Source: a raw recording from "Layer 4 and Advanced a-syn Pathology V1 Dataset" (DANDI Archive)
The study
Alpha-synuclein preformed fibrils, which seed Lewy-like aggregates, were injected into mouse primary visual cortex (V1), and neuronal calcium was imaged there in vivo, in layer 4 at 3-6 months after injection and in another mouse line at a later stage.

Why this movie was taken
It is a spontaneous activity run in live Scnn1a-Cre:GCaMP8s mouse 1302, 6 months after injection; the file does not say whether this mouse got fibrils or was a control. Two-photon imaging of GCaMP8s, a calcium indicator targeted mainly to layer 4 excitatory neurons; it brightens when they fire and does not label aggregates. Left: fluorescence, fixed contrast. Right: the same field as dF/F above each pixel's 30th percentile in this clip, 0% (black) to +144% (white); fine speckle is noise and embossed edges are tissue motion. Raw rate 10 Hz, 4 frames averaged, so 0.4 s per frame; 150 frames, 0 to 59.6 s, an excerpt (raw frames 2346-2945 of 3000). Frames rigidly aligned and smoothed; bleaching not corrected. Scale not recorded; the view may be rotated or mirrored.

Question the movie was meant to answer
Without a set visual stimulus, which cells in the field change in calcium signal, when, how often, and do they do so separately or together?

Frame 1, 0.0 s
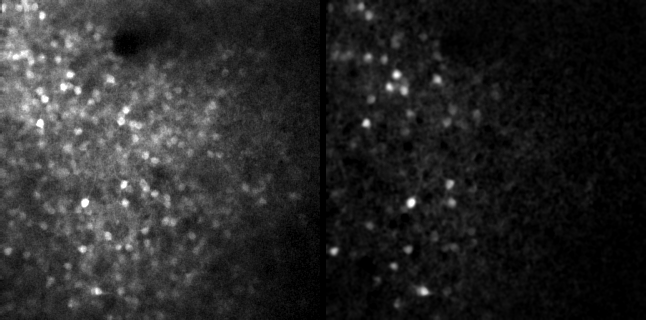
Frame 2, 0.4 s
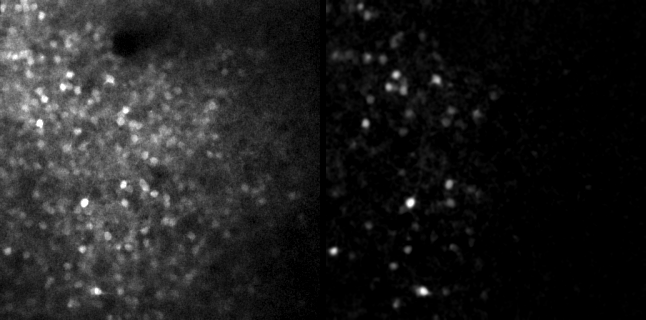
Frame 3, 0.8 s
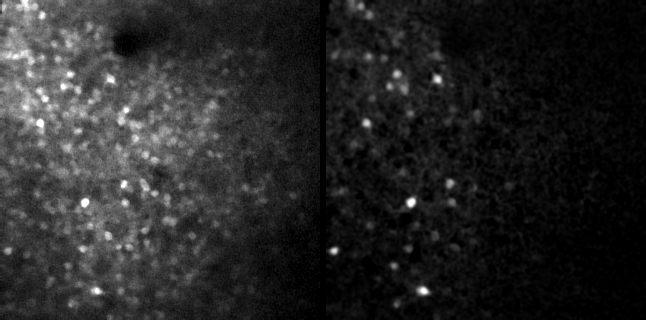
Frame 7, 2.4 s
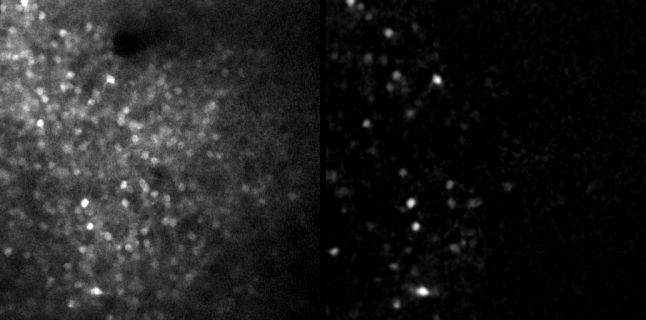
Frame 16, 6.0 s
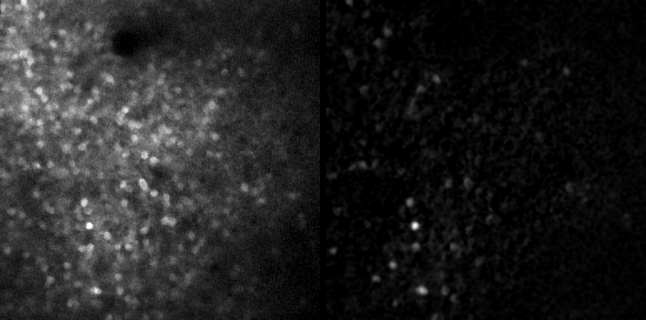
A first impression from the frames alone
The same distant neurons appear to be co-active three times in a minute, as a possible recurring layer 4 ensemble. The notes treat these as separate recruits, but the somata seem to sit at the same places. The lower bright soma and the wide edge soma are both raised in the first 6 s (the lower one from about 1.6 s). The pair that rises together at 30.8-32.0 s matches their positions to within about a soma width. At 54.4-54.8 s both sites are raised again, with the soma near the wide one, which had also been raised early on. Between these times they are mostly dim. The two main cells lie roughly a fifth of the field width apart, so neuropil bleed is a poor explanation. Inference: repeated shared input or a recurrent subnetwork. The earlier shuffle compared the number of onsets in a window and would not detect repetition by the same cells. The main rival is a focal plane that returns to the same depth.

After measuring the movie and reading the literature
Two distant neurons light together three times
Two nerve cells about a fifth of the picture apart really do brighten together three times in a minute, but only two of the starts can be compared as joint starts, a third cell joins twice, and the match is borderline once all pairs and time windows are allowed for.

The decisive test could not be run: the 2,400 raw frames outside this clip, with the pair fixed in advance, are not available here. What follows concerns one pair in one minute.

The observation is real. Two neurons, 2 of 112 active cells, lie 66 pixels apart in a 320-pixel field. They are bright together at the start of the clip, around 31-32 s and around 54-55 s, and dim between. Centroids hold to about a pixel, and tissue between them does not brighten. Averaging or alignment could not have made this.

Details narrow it. The neighbour of the wide cell joins 2 of 3 episodes. In the first, the wide cell is already high when the clip begins and the other steps up at 1.2 s. In the second they rise within a frame; in the third about 0.6 s apart.

Is it more than chance? Around the second and third episodes this is the most strongly repeated of 5,751 far pairs (r 0.96 each; family-wise P 0.0005, and 0-0.065 with other window edges). But those windows were set on this pair's own events. When any of 196 window pairs may be used, it ranks second, several other pairs score almost as high, and P is 0.062. Splitting the clip in halves gives P 0.15, and in the first half ten other cells match the wide cell better. Counts of repeated pairs at moderate thresholds are at chance. I call this borderline.

Focus is a weaker rival but leaves traces. Local texture covaries with both cells and predicts their shape in held-out stretches (r 0.81-0.90), and removing it over the whole clip cuts the pair's correlation to 0.39, though it stays 0.72-0.77 after 14 s. Yet inactive tissue does not change alike in episodes two and three, where a synthetic plane change of 10% or more would have shown, and nearby inactive neurons hardly move.

Other movies: the mouse's two other clips show different fields, so the cells cannot be followed. Of five other movies, one shows a repeated pair clearly above its own permutation level and one sits at the limit.

The record describes no ensembles, treatment or behaviour, and no source paper was found. Recurring spontaneous ensembles are established in layer 2/3 of mouse visual cortex (PMC8376248); fibril effects on correlation are reported elsewhere (PMC8643497) but cannot be linked to this mouse.

Verdict: seen, a repeated co-activation of one pair, ordinary in kind. Untested, its cause; wiring, common input, arousal and hindsight all remain open.

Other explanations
1. Hindsight among ordinary shared drive (about 50%). For: checks (halves), 15, 11 as above; counts of repeated pairs at r>0.80-0.85 are at chance (7 against 5.3, 1 against 1.2). Against: those counts have little power for one pair; the fixed-window maximum test is significant, and 7 pairs share two onsets within a frame where 3 are expected (P 0.025).
2. Repeated coupling or shared input (42%). See best explanation. One arousal or movement event could serve: six onsets fall in the frame at 30.4 s. No behaviour is recorded, so wiring and arousal cannot be separated.
3. Focus or motion (8%). For: local texture covaries with the traces (r 0.47-0.68; field-wide 0.31-0.47), held-out correlation of texture-and-motion regressors with LOW and WIDE is 0.81-0.90, though held-out R2 is poor (-0.59 to 0.62); in-sample R2 0.86 and 0.96, the latter 99th percentile of active cells; after such regression over the whole clip LOW-WIDE r falls to 0.39, but is 0.72 or 0.77 after 14 s; texture components shift about 2 SD in epoch 2; early texture resembles epochs 2 and 3 above null (0.24, 0.32; null 95% 0.09). Regressors may themselves contain cell signal. Against: inactive pixels share no change between epochs 2 and 3 (r -0.10), whereas injecting 10% or 20% of another plane gives 0.31 or 0.69 (null 95% 0.28); nearby 43 inactive somata change by -0.005 and -0.048; NEAR stays low in epoch 2. Mixing of 5% or blur below about 1.2 px would be missed.
4. Neuropil or optical bleed: rejected.
5. Fibril-driven synchrony: untestable, treatment unknown.

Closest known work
PMC8376248 (opened, passages) is the nearest: spontaneous and evoked ensembles in awake mouse visual cortex, defined by pairwise co-activity above circular-shift surrogates, some stable for weeks. Same: cells repeatedly co-active in spontaneous visual cortex activity. Differs: layer 2/3, GCaMP6, longer data, locomotion tested. Left as new: only that one candidate pair is seen in a layer-4-targeted line.
PMC8643497 (opened, passages): nine months after intrastriatal alpha-synuclein fibrils, layer 2/3 somatosensory neurons show higher pairwise correlation during whisking, not at rest. Differs: region, layer, injection site, group comparison; no repeated pair.
PMC6737089 (not opened; opening seen): layer 4 and 2/3 avalanches in mouse auditory cortex; layer 4 co-activity, not repeated membership.

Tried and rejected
Bleed and different cells at the three times: rejected. Shared focal depth as the main cause: not supported, not fully excluded. Circular-shift tests looked significant but break each epoch's shared structure. Any-overlap of three episodes is a weak test: 12 of 150 shifts of this pair reach it, ten of them within 9 frames of zero. My first draft relied on counts of repeated pairs, which cannot judge a single pair; checks replace it and moved me from hindsight towards undecided. Label permutation found excess repeated pairs between the first 24 s and 26-40 s (94 against 13.7); slow decay of clusters across the boundary may explain this, unresolved. A first motion script failed, replaced by a check.
Processing: 4-frame averaging and the slow indicator blur onsets, so order within about 0.4 s is unknown; averaging and rigid alignment (up to 3 px) could not create separate bright somata at fixed sites. The dF/F panel was not used for traces. The excerpt cuts off the start of epoch 1 and limits the count to three. Clipping affects epoch 1 only.

